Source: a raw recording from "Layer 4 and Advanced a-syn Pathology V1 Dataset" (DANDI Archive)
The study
Alpha-synuclein preformed fibrils, which seed Lewy-like aggregates, were injected into mouse primary visual cortex (V1), and neuronal calcium was imaged there in vivo months later. The files do not say whether this mouse received fibrils or was a control.

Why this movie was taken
It is one of many runs collected to follow V1 activity over months; this is a spontaneous activity run, 4 months after injection, in a live Scnn1a-Cre:GCaMP8s mouse. GCaMP8s is a calcium indicator targeted mainly to layer 4 excitatory neurons; it brightens when they fire and does not label aggregates. Two-photon imaging, one plane, 10 raw frames/s. Left: fluorescence, fixed contrast. Right: same field, rise above each pixel's 30th percentile in this clip (dF/F, black 0%, white +83%), so decreases are not shown; fine speckle is noise and embossed edges are tissue motion. The clip is a 59.6 s excerpt (raw frames 1306-1905 of 3000), four averaged per frame (0.4 s), so faster events are blurred. Frames were rigidly aligned and smoothed; bleaching was not corrected. Scale not recorded; orientation may be rotated or mirrored. The excerpt was not chosen for content and may be uneventful.

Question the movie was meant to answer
What spontaneous calcium activity, if any, do the labelled V1 neurons show, in which cells, when, and how is it distributed over the field?

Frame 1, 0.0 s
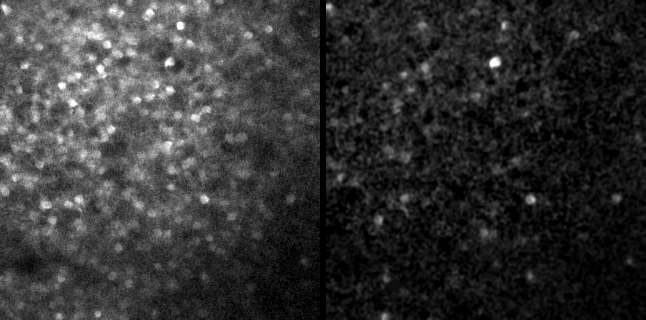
These are mostly layer 4 excitatory neurons of V1, the main cortical recipients of visual thalamic input, which amplify that drive through recurrent connections and pass it to the upper layers. When such a neuron spikes, voltage-gated channels admit calcium, GCaMP8s binds it and brightens, and the signal fades as calcium is extruded or buffered. During this spontaneous run, activity should reflect ongoing thalamic and cortical drive and the animal's state. The wider study asks whether seeded alpha-synuclein aggregation, which in other cortex causes spine loss [PMC5412764] and raised, more synchronous activity [PMC8643497], changes V1; this mouse's treatment is unknown and aggregates are invisible here.

At this moment the network is sparsely active. One neuron stands far above its own baseline, probably from a recent burst of spikes, while a scattering of other somata show weaker rises and most stay near baseline. The responders are dispersed, with no sign of a field-wide synchronous somatic event, although the diffuse signal between them is modestly raised. Many somata that are bright in raw fluorescence show little dF/F, so their brightness mainly reflects indicator level or steady calcium. Labelled cells look dense and bright on one side and dim toward the opposite corner, which could reflect expression, depth or optical access, so quiet there is less certain.

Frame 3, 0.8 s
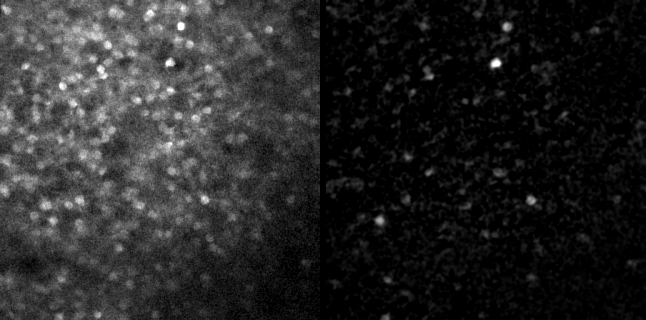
The most active neuron stays far above its baseline throughout. GCaMP8s signals from brief firing usually fall substantially within about a second, so it has probably kept spiking or started from a very large calcium load; the display limit could hide a partial decline. Two other strong responders also persist, and a neuron near the most active one brightens by 0.8 s, consistent with new spikes. These cells differ in timing and lie among quiet neighbours, so activity remains sparse rather than a shared burst.

The diffuse signal between somata drops across the field, mostly between 0.4 and 0.8 s, and several weak somatic rises fade. Falling activity in the surrounding dendrites and axons probably contributes, perhaps as common drive eases: nearly all the quiet somata dim together with the tissue around them, whereas a shift of focal plane should sharpen some as it blurs others. A general change in brightness is not excluded, so the faint losses cannot be read as silencing.

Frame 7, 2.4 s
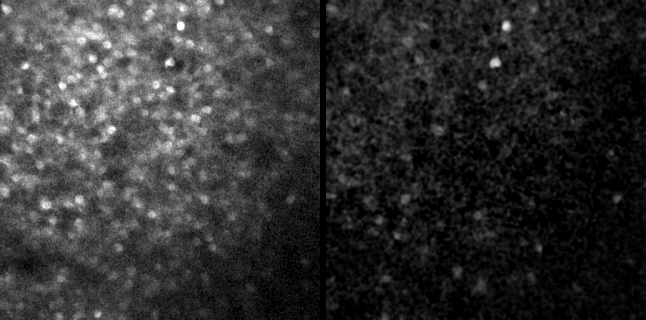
The two neighbouring neurons remain the dominant active cells. The one that was brightest stays high, then eases from 2.0 s, while its neighbour climbs further from 0.8 s, holds through 2.0 s and only then slips a little. Plateaus this long suggest continued spiking more than the tail of one brief burst. The other two strong responders fade, one mostly by 1.2 s and the other more gradually, as expected when firing stops and calcium is cleared. Activity thus stays sparse, with each cell on its own time course.

Between 2.0 and 2.4 s, diffuse signal triples over the densely labelled side, to about 10% dF/F, while the dimmer side does not change. Most quiet somata brighten slightly with it and their pattern is otherwise preserved, so a regional rise in local axons and dendrites is more likely than tissue moving through the focal plane. Few somata join it strongly, so it is at most a weak network event.

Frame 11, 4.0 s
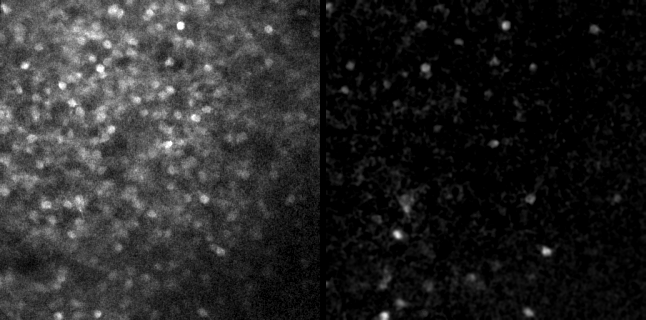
Activity appears to pass to a different sparse set of neurons, although one earlier cell persists. The neuron that led at the start declines steadily and is only weakly raised by 4.0 s, as expected when firing stops and calcium is cleared. Its neighbour eases to about half its peak by 3.2 s and then holds there through 4.0 s, so it probably keeps firing at a lower rate. In the densely labelled region another soma rises from 3.2 s, is strongest at 3.6 s and remains raised at 4.0 s, alongside weaker rises in scattered cells. Their overlapping onsets could reflect a brief shared input, though most neurons stay near baseline.

The strongest new signals lie toward the dimmer side and build over 2.8–3.6 s. Compact ones are probably spiking, but one cell looks elongated before it becomes compact and a streaky patch appears, so tissue moving into focus is an alternative for those. Diffuse signal falls, rises at 3.6 s to about its starting level, then drops by 4.0 s while many somata stay raised, so background and somatic signals are partly independent.

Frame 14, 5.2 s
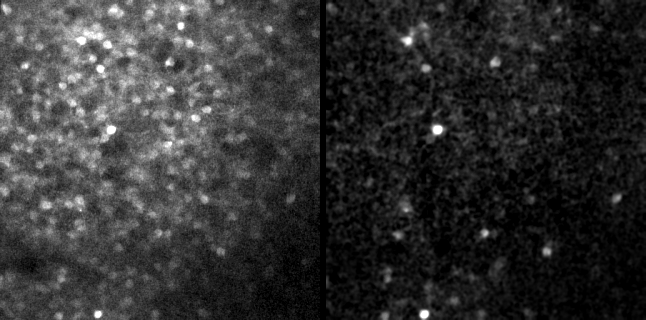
A new set of neurons takes over, and the clearest of them is probably firing repeatedly. In the densely labelled region, one soma rises by 4.4 s, strengthens at 4.8 s and reaches the display limit by 5.2 s. GCaMP8s responds quickly, so this stepwise climb suggests calcium adding up over successive spikes. The cell brightens in place as a compact soma while its neighbours stay steady, which favours firing over a focus shift.

Other cells follow their own timing: a neuron at the field edge rises at 4.4 s and stays very strong from 4.8 s, another in the dense region jumps at 5.2 s, and a weaker responder peaks near 4.8 s and then eases. The neuron that led at the start, almost back at baseline at 4.0 s, also rises again from 4.4 s, so recruitment can return to the same cell. Meanwhile several earlier responders fade, consistent with calcium clearance. The staggered onsets argue against one synchronous burst, but partly shared drive remains possible, because the diffuse signal, probably partly neuropil, rises at 4.4 s as several of these cells do, dips, and rises again.

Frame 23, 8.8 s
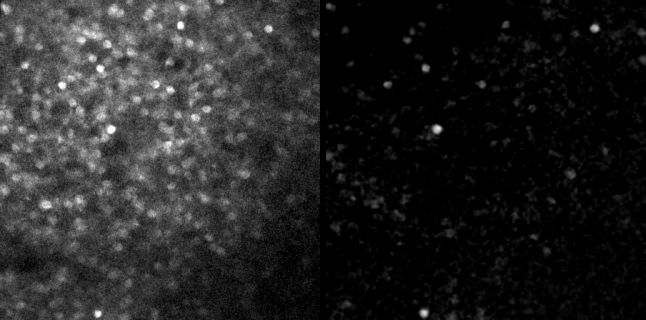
Two neurons sustain their activity while the cast around them changes. The soma that climbed stepwise before 5.2 s stays at the display limit to about 7.6 s and eases only modestly by 8.8 s. The one at the field edge stays strong to 7.6 s, falls to roughly half at 8.0 s and strengthens again by 8.8 s. Over three seconds this far outlasts a typical GCaMP8s decay from brief firing, so both probably keep spiking, the second in separate bouts. The dense-region neuron that jumped at 5.2 s instead holds until 6.4 s and drops by 7.2 s, consistent with firing stopping and calcium clearing. A weakly active neighbour brightens at 7.6 s and eases by 8.8 s, while a distant cell toward the dimmer side builds from 7.6 s, peaks at 8.4 s and begins to ease. This staggered recruitment again argues against a shared burst.

Diffuse signal rises around 7.2 s and falls sharply by 8.8 s, yet several somata remain clear. Quieter surrounding axons and dendrites probably explain this, since quiet somata dim together without changing their pattern; the loss of background may also exaggerate the late somatic declines.

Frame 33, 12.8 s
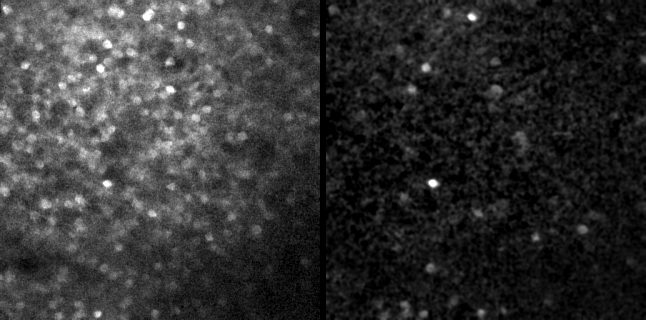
The network passes through a lull, then becomes active again with mostly different leading neurons. The sustained dense-region soma falls sharply by 9.6 s and is near baseline by 11.6 s, while the field-edge neuron declines more slowly. Both probably fire less, letting calcium clear. Activity does not stop: the neuron beside the dark gap in the labelled tissue, the same cell that led at the start, rises at 10.0 s, peaks near 10.8 s and then eases, just as the diffuse signal reaches its low.

From 11.6 s the diffuse signal rises broadly and stays raised. Another dense-region soma, faint at 10.8 s, climbs to the display limit by 12.0 s and holds; a second neuron appears strongly at 12.0 s, and an earlier weak responder strengthens again. These overlapping onsets make shared thalamic, recurrent or state-related drive more plausible than in earlier intervals, with neuropil joining in. Most somata remain weak, so this is partial recruitment rather than a network-wide burst.

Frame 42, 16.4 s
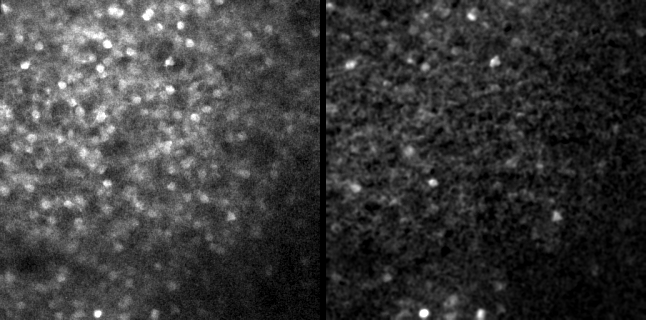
The network repeats its cycle of lull and renewed activity, and much of the same cast returns. The dense-region soma that saturated at 12.0 s holds through 13.6 s, then declines to a modest signal by 15.2 s, probably as firing slows and calcium clears. Another dense-region neuron appears faintly at 13.6 s, peaks at 14.0 s and nearly disappears by 15.2 s, a short transient consistent with one brief burst. It fires as the diffuse signal falls, so individual cells can be recruited against the background trend.

A dimmer-side cell, faint at 15.2 s, peaks at 15.6 s, just before the diffuse signal rises steeply at 16.0 s to its highest level so far. The second neuron of 12.0 s is also up by 15.6 s. With the rise, the saturated soma strengthens again, as do the neuron beside the dark gap, perhaps a vessel, and two field-edge cells, one of them the earlier sustained neuron; another dense-region soma follows strongly at 16.4 s. This second pairing of neuropil and somatic rises supports a slowly fluctuating shared drive, possibly arousal-related, acting on a recurring subset. Streaky texture at 16.4 s points to some tissue motion too, and most somata remain weak.

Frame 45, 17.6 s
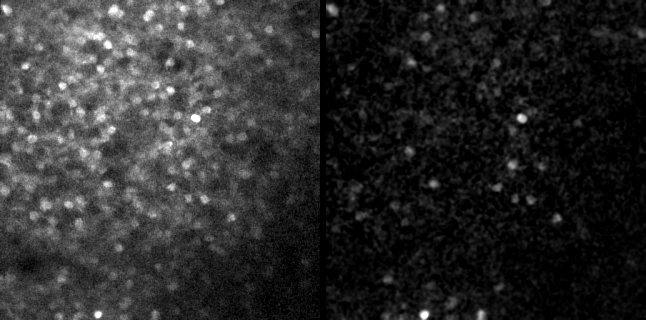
Activity spreads briefly to more neurons and then narrows as the background drive eases. One soma near the border between dense and dim labelling, close to baseline at 16.4 s, jumps to the display limit by 16.8 s and stays strongly raised through 17.6 s. Its abrupt onset and hold suggest a burst followed by continued firing. A neuron near it also rises at 16.8 s, and several weaker somata nearby become evident by 17.6 s. Shared local input could link them, but neighbouring somata also sharpen in raw fluorescence with little dF/F, so refocusing may explain the weaker ones.

Meanwhile, the neuron beside the dark gap and another in the dense region fade stepwise, as expected when firing wanes and calcium is cleared, while one field-edge cell stays very bright throughout. The diffuse signal is still high at 16.8 s, when more somata are visibly active than at any earlier moment, and falls to less than half by 17.6 s as their number drops. The strongest new response thus starts within the surge rather than after it, which fits a shared fluctuation that raises the chance of firing without dictating which cells respond.

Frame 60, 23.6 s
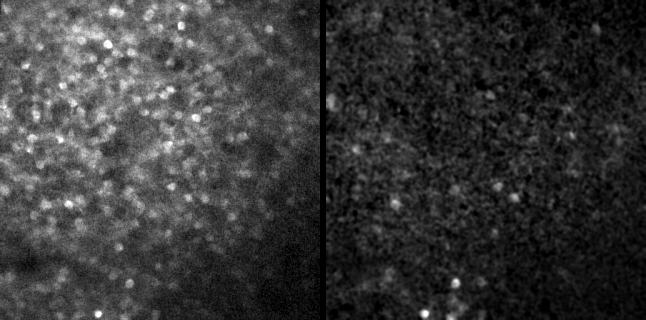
The network falls into two deep lulls, as low as that near 10.8 s, then begins to recover with mostly different neurons. The strong soma near the dense-dim border drops markedly by 18.4 s and is near baseline by 19.6 s, consistent with its firing ending and calcium clearing. Diffuse signal is low at 18.4–18.8 s, rises briefly at 19.6 s, then is almost absent at 21.6 s. Few somata stay active then and quiet ones dim together, so local drive has probably eased.

The bright field-edge neuron persists through the lulls and across the whole six seconds, suggesting sustained firing that does not follow the diffuse signal, or unusually slow calcium handling. A small group of cells beside it also stays raised from about 19.6 s, so local shared input is possible. A dense-region soma appears by 20.8 s and also survives the low. As diffuse signal recovers at 22.4–23.6 s, another dense-region neuron brightens, and a cell near the field-edge neuron, faint before, becomes strong. This again favours partly shared, slowly varying drive over synchronous bursting.

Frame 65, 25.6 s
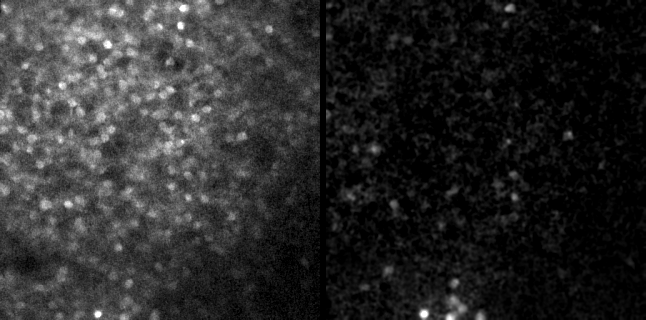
The recovery was brief: the background slides back within two seconds, while a few neurons keep their own schedules. The diffuse signal falls unevenly, with a rebound at 24.4 s, to about a third of its level by 25.6 s, probably as local drive eases. The neuron near the bright field-edge cell falls from its peak by 24.0 s and weakens further by 25.2 s, so its strong signal probably came from a short burst. A dense-region soma also fades after 24.0 s, while another strengthens at 24.4 s, then declines as calcium clears.

Against that falling background, a soma at the opposite edge of the densely labelled side becomes strong by 25.2 s and is still raised at 25.6 s. It brightens in raw fluorescence too, more than its neighbours, which favours new firing. The persistent field-edge neuron remains very bright, and one of the cells beside it, already raised since about 20 s, strengthens further by 25.6 s. Their proximity and long joint activity could reflect shared local input, but motion at the edge is also possible.

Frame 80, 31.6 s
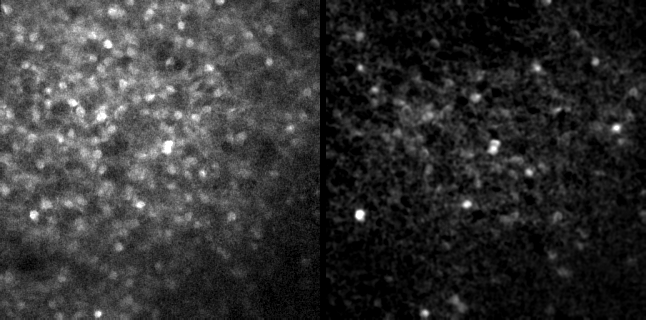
The network stays quiet for several seconds, then recruits a new set of neurons before the background recovers. Diffuse signal is low at 27.6 s and nearly absent at 29.6–30.0 s, yet a dimmer-side soma is already strongly raised at 28.8 s, holds at 29.6 s and falls to about half by 31.6 s, consistent with a spell of firing. A thin process leading to it at 28.8 s may be its dendrite.

Two touching somata in the dense region emerge over 28.8–29.6 s and intensify together, suggesting shared input, though signal spill between them is possible. Another soma appears strongly by 30.4 s, and one that was weak then reaches the display limit by 31.6 s, when a neuron at the dimmer-side field margin also becomes very bright. Diffuse signal now rises across a middle band, consistent with neuropil joining in, but embossed texture nearby also implicates motion. Somatic recruitment thus led the background this time.

The persistent field-edge neuron finally weakens, as do its neighbours, probably as firing wanes, though edge motion could contribute.

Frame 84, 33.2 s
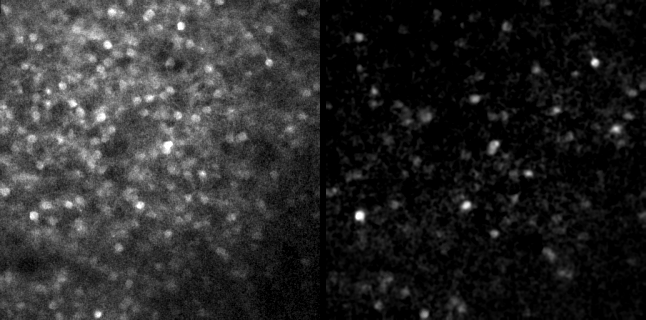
The diffuse signal subsides while a core of neurons stays active, so the recovery at 31.6 s proves brief. It remains raised through 32.4 s, then drops to a low by 33.2 s, probably as surrounding axons and dendrites quieten, though focus drift could deepen the fall. The dense-region soma that reached the display limit barely changes, and the one that appeared by 30.4 s also persists; both probably keep firing.

The touching somata now part ways: one dims at 32.0–32.4 s while its partner stays bright, then both ease. Signal spill alone therefore cannot explain their earlier joint rise, though small shifts in focus could alter their balance.

New recruitment continues against the falling background. A dimmer-side soma, weak at 32.0–32.4 s, strengthens stepwise to become very bright by 33.2 s, also in raw fluorescence, which favours renewed spiking. A cell at the dense-region edge appears only around 32.4 s, consistent with a brief burst. Elongated signals on the dimmer side more likely reflect motion.

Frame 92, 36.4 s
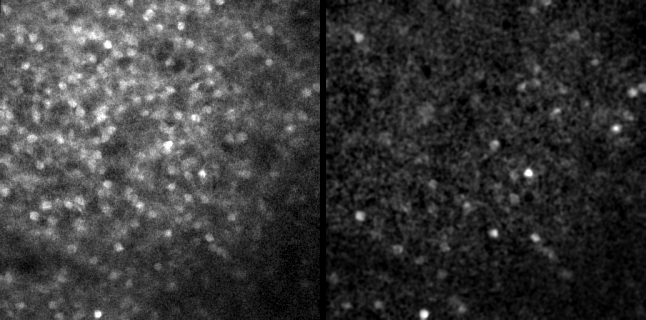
The network sinks into one of its deepest lulls, then re-engages abruptly. Diffuse signal is almost absent by 35.2 s, and the very bright dimmer-side soma and the touching pair fade with it, as expected when drive eases and calcium clears. The dense-region soma that had appeared by 30.4 s stays strong through that low, so its firing was not following the background; it weakens only by 36.0 s, just as the rest recovers. The soma that had reached the display limit at 31.6 s instead dims to about half in the lull and strengthens again at 35.6–36.0 s, so it does follow the recovery.

By 36.0 s diffuse signal has risen across nearly the whole field, the dimmer side included, and it persists at 36.4 s. Such breadth suggests a surge of activity in axons and dendrites, perhaps from thalamic input or arousal. A soma at the dense-dim border, weak throughout the lull, climbs to the display limit by 36.4 s, and two near the field edges strengthen, one of them the formerly persistent field-edge neuron. Most somata stay modest, so recruitment remains partial. An elongated signal beside a dimmer-side soma is as broad as a cell body, so it is more likely blurred neighbouring somata than a dendrite.

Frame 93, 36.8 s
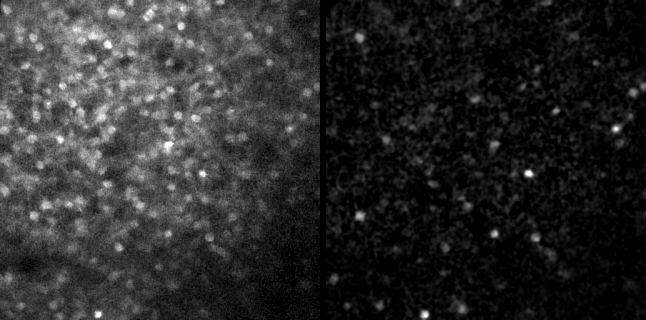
The broad surge ends almost as abruptly as it began, leaving the strongly active neurons behind. Diffuse signal falls across the field within 0.4 s, on the dimmer side too, so the surge lasted only about a second. Surrounding axons and dendrites probably quieten as a brief shared input ends; nearly all quiet somata dim together and keep their pattern, which does not look like a focus shift, although a general brightness change could contribute.

The soma at the dense-dim border stays at the display limit, and the strong cells near the field edges stay well raised. Their calcium therefore does not track the background, and they are probably still firing or clearing a large load. Two dense-region somata become clearer just as the background falls, consistent with a few late spikes, though both remain weak and slight refocusing could reveal them.

On the dimmer side, the elongated dF/F signal beside a bright soma weakens, but its blurred, soma-wide outline is still there in raw fluorescence. It is therefore probably out-of-focus neighbouring cells that dim with the rest of the tissue, rather than a dendrite losing calcium.

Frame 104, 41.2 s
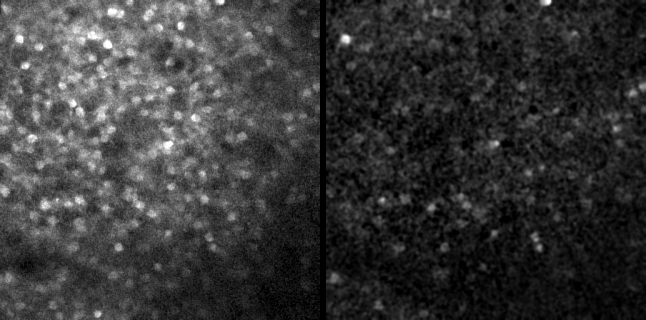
The network drains into another lull, then re-engages with different leading neurons. The dense-dim border soma fades from 37.6 s to a weak signal by 39.6 s, as expected once firing slows and calcium clears. A dense-region soma on the opposite side, the one that saturated at 31.6 s, instead peaks again near 38.8 s, is still clear at 39.2 s and weak by 40.4 s, so it probably fired again as its peers declined. The neuron at the dimmer-side field margin eases only after 39.2 s. Diffuse signal rises briefly at 38.0 s and is almost absent at 39.2–39.6 s.

A small cluster in the lower dense region appears at 40.4 s, before the background recovers; neighbouring cells could share local input. By 41.2 s diffuse signal covers most of the field and two other somata near its margins become very bright, one in the dense region also clearly brighter in raw fluorescence, which favours firing. Renewed shared drive is plausible: small dark spots beside somata suggest slight tissue displacement, but almost all quiet somata brighten together, as a broad rise in surrounding axons and dendrites would make them do.

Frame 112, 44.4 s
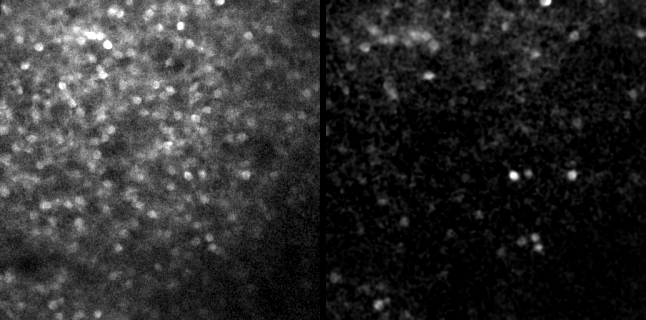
The network enters its strongest shared rise so far, and a new group of neurons becomes active near the dense-dim border. Diffuse signal climbs until 42.0 s, when it averages about 14% dF/F and exceeds every earlier surge, on the dimmer side too; broad activity in axons and dendrites is the likeliest source. Two somata at about the same depth into the dimmer side, and a weaker neighbour beside one of them, emerge by 42.4 s, strengthen at 42.8 s and stay raised to 44.4 s. They become clearer in raw fluorescence as compact cells, which favours sustained firing. Their shared onset suggests common input, but they soon diverge: one reaches the display limit while the other eases. A touching pair farther into the dimmer side is brightest over 42.4–43.2 s, then declines. The very bright dense-region soma of 41.2 s eases stepwise to about half by 42.4 s, probably as its firing slows.

Diffuse signal rebounds at 43.6 s, then falls. By 44.4 s it is nearly absent centrally, yet a band of adjacent somata and neuropil in the upper dense region has stood out since 44.0 s. Local shared drive could explain this, although a blurred elongated signal nearby means motion may contribute.

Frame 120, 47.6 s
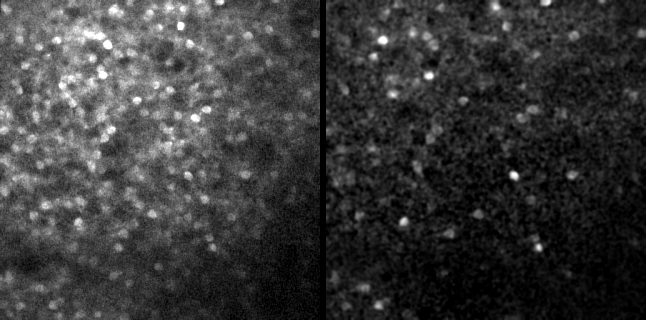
The network drops into a brief lull, then recruits several dense-region neurons. The upper band of somata and neuropil fades by 44.8 s as diffuse signal nearly vanishes, so any local drive there was short-lived. Diffuse signal returns by 46.0 s, mainly over the densely labelled region, dips at 47.2 s and rises strongly across the field at 47.6 s.

One dense-region soma, moderately raised at 45.6 s, strengthens through 46.4 s and stays very bright. Two others, one higher and one lower in the region, rise over 46.0–46.4 s with the returning background and are strong by 47.2 s, despite the dip. Their sustained, compact signals favour renewed firing, and their overlapping onsets allow partly shared input.

The saturated dense-dim border soma dims sharply at 45.6 s and is back at the display limit by 46.0 s. Renewed spiking could do this, but its altered outline makes a momentary focus shift plausible. Its weaker neighbour then fades, while one cell of the touching pair outlasts its partner, so close neighbours again diverge.

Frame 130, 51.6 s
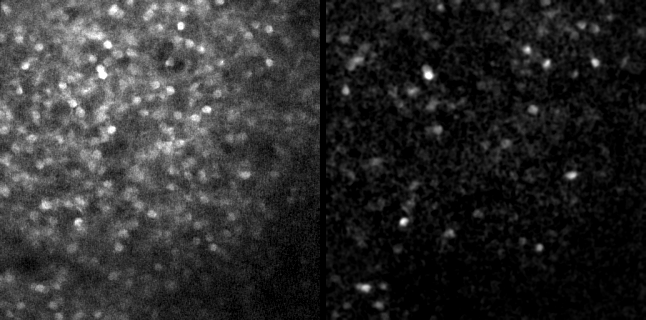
This is the most widely active phase so far, and leadership changes within it. The diffuse signal peaks at 48.4 and 49.6 s, near 14% dF/F, and stays high until 51.2 s on both the dense and dimmer sides. Around 48.4 s about one in eight well-resolved somata is clearly raised, more than at any earlier moment. A shared rise in thalamic, recurrent or arousal-related drive would recruit neuropil and somata together like this, although most somata still stay near baseline.

The saturated dense-dim border soma eases from 48.0 s, holds at an intermediate level to 50.0 s and is largely gone by 50.8 s, as expected when firing slows and calcium clears. A soma farther into the dimmer side, active earlier, returns to the display limit by 49.6 s. A field-margin neuron saturates over 48.0–49.2 s and fades by 51.6 s. One dense-region soma stays very bright throughout, probably through continued spiking, and at 50.8 s a touching cell brightens beside it in raw fluorescence too; shared input or slight refocusing could explain that pairing.

Horizontal streaks at 49.6 s show that motion adds to the signal. By 51.6 s the background has halved, yet several upper-field somata remain strong, so the decline spares individual neurons.

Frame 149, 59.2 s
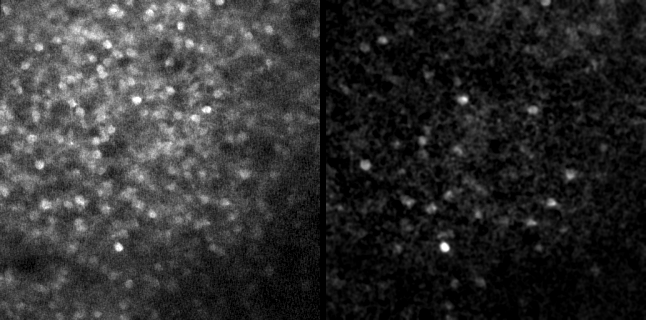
The network falls back to a lower level of activity with few active neurons, then recruits a new set at the end. Several upper-field somata fade by 52.8 s, and diffuse signal is almost absent at 52.0 and 54.0 s, probably as local drive eases. It returns briefly at 55.6 s, mainly in the upper field, and reaches another low at 58.4 s. The very bright dense-region soma stays strong through 55.2 s, then weakens by 56.8 s and is nearly gone by 59.2 s, as expected when prolonged firing stops and calcium clears. Its touching partner fades by 52.8 s, so their pairing was brief. A neuron at the upper field edge, active earlier, fires again near 57.2 s, outside any diffuse surge.

A lower dense-region soma dips, strengthens again at 55.2 s and fades by 59.2 s, consistent with two firing episodes. A soma below it climbs from 58.0 s, while the background is still low, and reaches the display limit at 59.2 s as diffuse signal recovers and two others in the dense region emerge. All three also brighten in raw fluorescence, favouring firing. Shared drive is plausible for the late pair, but the first cell led it, so recruitment stays sparse and only partly follows the background.

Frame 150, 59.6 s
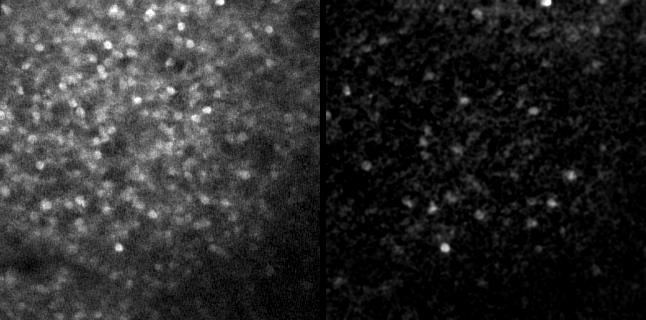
The newly recruited group is already losing calcium, so its strongest firing was probably brief. The lower soma that had climbed to the display limit eases but remains the strongest there, while the other two dense-region somata, which appeared only at 59.2 s, lose much of their rise. All three also dim in raw fluorescence in place. A partial fall within 0.4 s fits GCaMP8s decay after a short burst, in contrast to the multi-second plateaus seen earlier.

Activity meanwhile shifts toward the upper margin. A soma at the field edge, already strongly active two seconds before, returns to the display limit, and a second upper soma strengthens. Faint diffuse signal largely persists around them while it falls across the middle and lower field. Local shared input could explain this, though edge motion could contribute. Several weaker somata barely change, and a small one near the dense-region margin newly appears. The excerpt thus ends with recruitment still sparse and changing, without a field-wide burst.

